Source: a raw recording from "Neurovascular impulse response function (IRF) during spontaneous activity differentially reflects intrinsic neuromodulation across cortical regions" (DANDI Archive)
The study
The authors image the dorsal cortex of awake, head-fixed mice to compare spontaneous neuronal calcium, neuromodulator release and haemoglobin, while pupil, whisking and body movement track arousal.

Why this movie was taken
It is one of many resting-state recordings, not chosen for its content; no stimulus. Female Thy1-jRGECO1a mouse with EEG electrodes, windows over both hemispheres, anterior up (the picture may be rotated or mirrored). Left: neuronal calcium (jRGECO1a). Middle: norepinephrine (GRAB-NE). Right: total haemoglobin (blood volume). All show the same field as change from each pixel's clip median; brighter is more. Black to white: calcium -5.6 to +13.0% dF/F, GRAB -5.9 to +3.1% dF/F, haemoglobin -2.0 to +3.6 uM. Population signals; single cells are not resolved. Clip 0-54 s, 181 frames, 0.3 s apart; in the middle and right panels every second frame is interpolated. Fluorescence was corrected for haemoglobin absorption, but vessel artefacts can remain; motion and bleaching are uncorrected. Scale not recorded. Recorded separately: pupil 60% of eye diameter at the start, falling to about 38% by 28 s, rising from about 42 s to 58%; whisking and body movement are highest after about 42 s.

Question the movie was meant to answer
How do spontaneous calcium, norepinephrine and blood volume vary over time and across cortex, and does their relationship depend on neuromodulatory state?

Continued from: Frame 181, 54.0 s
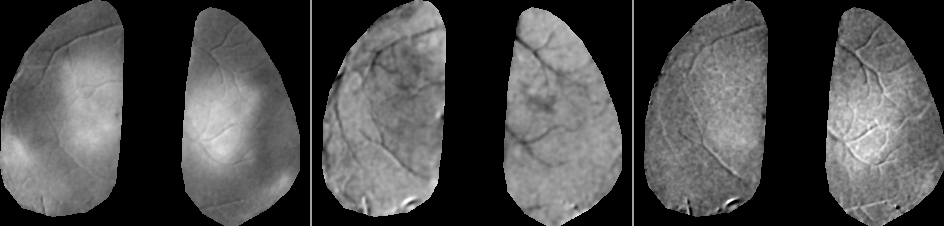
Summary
Excitatory neurons fire together in patches, probably through recurrent, callosal and thalamic drive. Arterioles answer that firing with a delayed inflow of blood, while locus coeruleus norepinephrine can adjust both neurons and vessels. Early on, with a wide pupil (0-14 s), calcium foci were small and brief. As the pupil shrank, larger patches, bilateral bursts and deep lulls appeared (16.8-41.4 s), often with medial and lateral cortex in opposition. Blood volume then was dominated by diffuse swings a few seconds long, but small local rises of up to about 0.6 uM followed the firing by about a second (20.4, 24.6, 33.0, 37.8 s). As the animal roused, a sustained burst (42.6-44.7 s) was followed, between 43.2 and 43.8 s, by filling of surface vessels over the active cortex. Filling outlasted the medial burst, spread into lateral cortex from 45.6 s after lateral firing, and relaxed by 48.6 s. A medial burst (49.8-52.5 s) was again followed by medial filling, and a third burst began at 53.4 s. GRAB-NE often mirrored blood volume, so true norepinephrine remains uncertain.

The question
The movie answers this partly. Calcium varied within fractions of a second and by region (22.8 and 35.7 s). Blood volume varied over seconds, and its local pattern followed the calcium pattern with a lag of about 0.6-1.8 s throughout. Once each hemisphere's average is removed, the correlation at 1.2 s lag is 0.17 at 0-20 s, 0.42 at 20-42 s and 0.63 after 41 s. So coupling was present with a small pupil, but blood volume rose about two to three times more per unit calcium during rousing. A second recording of this mouse shows a similar contrast. State is not the only explanation: the rousing bursts were also longer and stronger, some calcium was clipped, and movement increased. Norepinephrine's role is not resolved. GRAB-NE was about 0.5% lower at 21-28 s than before 14 s, but it rose again at 35-42 s with the pupil still small, and it fell during rousing, when noradrenergic axons are normally active (PMC10238096). Vessels bright at 22.8 s and dark at 45.3 s indicate residual haemoglobin absorption, and a mouse with a norepinephrine-insensitive sensor shows vessel-shaped signals too. That control lacked the fast diffuse mirroring seen here, so absorption may not explain all of it. Blood volume and GRAB-NE were sampled every 0.6 s, so breathing or heartbeat could also masquerade as slow swings. One arousal cycle cannot establish state dependence.

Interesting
1. Medial and lateral cortex often oppose each other, with a small pupil (32.1, 35.7 s) and a wide one (49.8, 54.0 s). They may be competing networks gated by thalamus or inhibition. I am fairly sure of the pattern, not the cause. Test: correlate the regions across many runs sorted by pupil size, then silence one territory and record the other.

2. Bilateral bursts produced unequal vascular responses (45.3, 52.8 s), and the same hemisphere fills more in another run of this mouse. The hemispheres may differ in arteriolar tone or reactivity, perhaps because of surgery, or in optical clarity. GRAB-NE nevertheless darkened more in the less-filled hemisphere, so its artefact does not simply scale with blood volume. I am fairly sure of the asymmetry. Test: image arteriole diameter during matched bilateral stimulation, across mice.

3. A medial frontal patch and a ring-like patch opposite recur in GRAB-NE, bright at 8.4-9.6 s and dark at 45.3 s. The ring returns in another run of this mouse, and a second sensor mouse shows a similar patch and ring. Because they brighten and darken with the whole cortex, uneven sensor expression, perhaps around injection sites, or dense small vessels is likelier than a local norepinephrine domain. Test: map sensor expression and vessels histologically, and ask whether the same areas appear in mice with the norepinephrine-insensitive sensor injected at matching sites.

